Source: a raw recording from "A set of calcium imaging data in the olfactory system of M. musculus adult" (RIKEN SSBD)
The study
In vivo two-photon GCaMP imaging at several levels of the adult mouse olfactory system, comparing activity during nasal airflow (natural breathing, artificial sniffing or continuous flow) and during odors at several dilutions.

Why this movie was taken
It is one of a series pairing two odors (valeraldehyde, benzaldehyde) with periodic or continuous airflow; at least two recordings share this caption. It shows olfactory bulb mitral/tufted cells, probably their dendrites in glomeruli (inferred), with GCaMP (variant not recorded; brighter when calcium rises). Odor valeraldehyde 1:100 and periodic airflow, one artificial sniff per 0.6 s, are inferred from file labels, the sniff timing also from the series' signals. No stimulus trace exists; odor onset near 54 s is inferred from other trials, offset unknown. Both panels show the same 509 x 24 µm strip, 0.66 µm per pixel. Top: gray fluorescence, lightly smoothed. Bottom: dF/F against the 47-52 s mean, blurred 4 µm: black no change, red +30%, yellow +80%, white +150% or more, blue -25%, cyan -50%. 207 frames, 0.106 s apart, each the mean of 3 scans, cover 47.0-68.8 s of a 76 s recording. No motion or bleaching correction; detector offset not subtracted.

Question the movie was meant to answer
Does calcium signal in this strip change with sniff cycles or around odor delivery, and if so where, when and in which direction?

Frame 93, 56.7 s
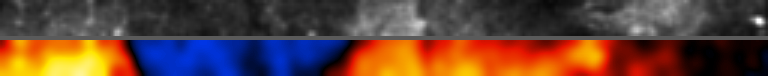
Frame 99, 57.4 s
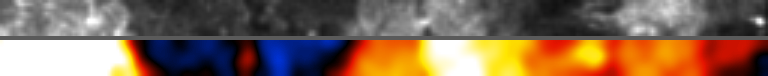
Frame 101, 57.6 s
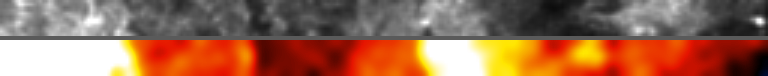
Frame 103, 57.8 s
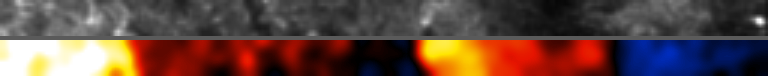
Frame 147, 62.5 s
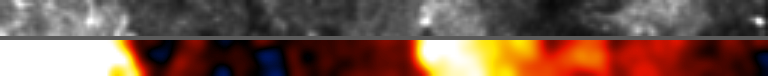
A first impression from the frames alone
During odor the second glomerulus's sniff response first lags, then shrinks, and its timing recovers afterwards. Seen: before odor, the second glomerulus rises with or just after the first and ahead of the third. At 57.4 s it is still below average while the first and third are high. It peaks only as they fall (57.6-57.7 s), then loses height sniff by sniff to about 5-10% by 62.5 s, against about 20% with airflow alone. After odor it again peaks with the first and before the third. Inference: odor both delays and suppresses an airflow response. Inhibition from strongly driven neighbours or slower, adapting sensory input could do this, and the lag and the shrinkage may have separate causes.

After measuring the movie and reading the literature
Odor delays and weakens a glomerulus's airflow rhythm
In one field of a mouse's olfactory bulb, a glomerulus that brightens with every puff of clean air did so later and more weakly by the end of odor delivery in all four puffed-air recordings, two with each of two odors.

What could not be tested comes first. These movies cannot show whether odor acts on receptor neurons or through bulb inhibition, and the likely source paper (Iwata et al. 2017) is not openly readable. All counts concern one glomerulus in one field.

Several glomeruli here brighten with each artificial sniff of clean air. The question is whether odor delays and weakens this in the second glomerulus. It does in 4 of 4 periodic-airflow movies, two with each odor. In the main movie the half-rise moves about 65 ms later by late odor, the peak about 120 ms later, and height falls from 0.79 to 0.45 of baseline. The far-right glomerulus keeps its late-odor timing in all four.

The reader's order is wrong. The lag does not come first and then yield to shrinkage: it builds over several sniffs and lasts to the end. The swapped order against the third glomerulus also reflects a roughly 100 ms advance of that glomerulus, and the first glomerulus hardly follows airflow without odor.

Processing did not create the lag. A simulation with loss of height, the measured trend, noise and the movie's frame interval shifts the half-rise by 0-2 ms, against 47-78 ms seen, and recovers an imposed 60 ms delay. It did not model the three-scan average separately or the 8-bit display. Removing neighbours' light enlarges the lag.

Odor does not simply add its own response. In continuous airflow the odor-only rhythm is small, and adding it to the airflow rhythm predicts little lag and no loss of height, provided odor acts alike in both airflow modes.

Are lag and shrinkage separate, as the reader wondered? The evidence is mixed. After valeraldehyde, timing is nearly normal in a few sniffs while height stays near 60% (2 of 2); after benzaldehyde both stay altered (0 of 2). Benzaldehyde lowers height on the first odor sniff (2 of 2), but valeraldehyde first raises it (2 of 2). Within odor, lag and height move together in 4 of 4. A single process remains possible.

My best explanation, inferred, is loss of the early airflow-driven part by inhibition or reduced sensory input, plus adaptation. The nearest paper I opened, PMC4672005, reports that adaptation shrinks and delays mitral/tufted odor responses, by smaller amounts. What is left is that odor does this to a clean-air rhythm, and that is very probably within Iwata et al.'s subject. I rate it a new case of a known kind.

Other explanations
1. Sensory adaptation of a weakly odor-activated receptor, giving later, smaller input (about 0.35 as main cause; overlaps with the best explanation). For: with valeraldehyde G2 rises then declines, and height stays low after odor; adaptation delays and shrinks M/T responses (PMC4672005); M/T suppression usually mirrors glutamate input (PMC8059884). Against: benzaldehyde cuts height on odor sniff 1, 2 of 2; published adaptation delays are about 4-24 ms against 47-78 ms here, though the measures differ.
2. Simple addition of a late odor response to an unchanged airflow response (about 0.1). For: the odor-only G2 rhythm in 108 is late (about 180 ms), and for N23 addition predicts the lower height. Against: it predicts 51-55 ms and no height loss for G2 with valeraldehyde, and 42-43 ms with benzaldehyde against 78-126 ms observed.
3. Out-of-focus light from neighbours (below 0.05). Against: G1 and gap signals are earlier in the sniff; subtraction enlarges the lag.
4. Changed airflow or valve timing (below 0.05). Against: G5 half-rise unchanged in late odor, 4 of 4. Note: after odor G5 is up to 20 ms early in 3 of 4 (p 0.0002-0.025), opposite in sign to the lag.
5. Frame averaging, trend or reduced height biasing latency (below 0.05). Against: simulation gives 0-2 ms.
6. Motion or saturation (below 0.05): shift at most 0.14 px in odor; 0.03% saturated. Post-odor shifts reach 0.6 px.

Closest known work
Nearest paper opened: PMC4672005. Awake mouse M/T spiking; over repeated odor sniffs excitatory responses shrink and are delayed (medians 4-24 ms). Same direction; it concerns odor responses, not a clean-air rhythm, and delays are smaller. What is left as new beside it is the delay and weakening of an airflow rhythm by odor, which Iwata 2017 probably already covers.
- Iwata et al. 2017 (no PMC id; not opened, seen only as a citation): probably the same data; airflow-driven M/T rhythms and odor phase.
- PMC8059884 (opened): glutamate and calcium in M/T glomeruli over successive inhalations; adapting, facilitating and suppressive types, presynaptic and postsynaptic signals correlated. The passages read do not treat phase shift of an airflow rhythm.
- PMC6597857 (opened): single inhalations; diverse M/T latencies, some clean-air responses, inhalation-linked suppression. The passages read do not treat odor delaying a clean-air response.
- PMC12506969 (opened): airflow and odor in the bulb's inhibitory network; the passages read show no sniff-phase shift.
- PMC13116878 (opened): reports that airflow drives about 50% of glomeruli in OSN axons and, citing Iwata, 80% in mitral dendrites.
- PMC7335155 (opened): odor antagonism in OSNs, a possible peripheral route.
- PMC3610170 (opened): M/T imaging with valeraldehyde 1:100; the passages read show no such shift.

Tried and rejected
- Linear sum of airflow and odor-only rhythms: fails for G2.
- Leakage from G1 or the gap: subtraction enlarges the lag.
- Gain loss with frame sampling and slow trend: 0-2 ms simulated shift against 47-78 ms.
- Sniff-clock change in late odor: none in G5, 4 of 4.
- 'On time at the first odor sniff' as evidence for separability: dropped, because odor arrival is within about one frame of that half-rise in several regions.
- Motion during odor, duplicate frames, saturation: negligible.
- A check stopped with an indexing error after the first movie; rerun as a check.
- Not possible here: sensory-axon imaging of this glomerulus, lower dilutions, GABA block, a stimulus trace, the unaveraged 28 Hz scans. PMC6596515 is not in the open collection.

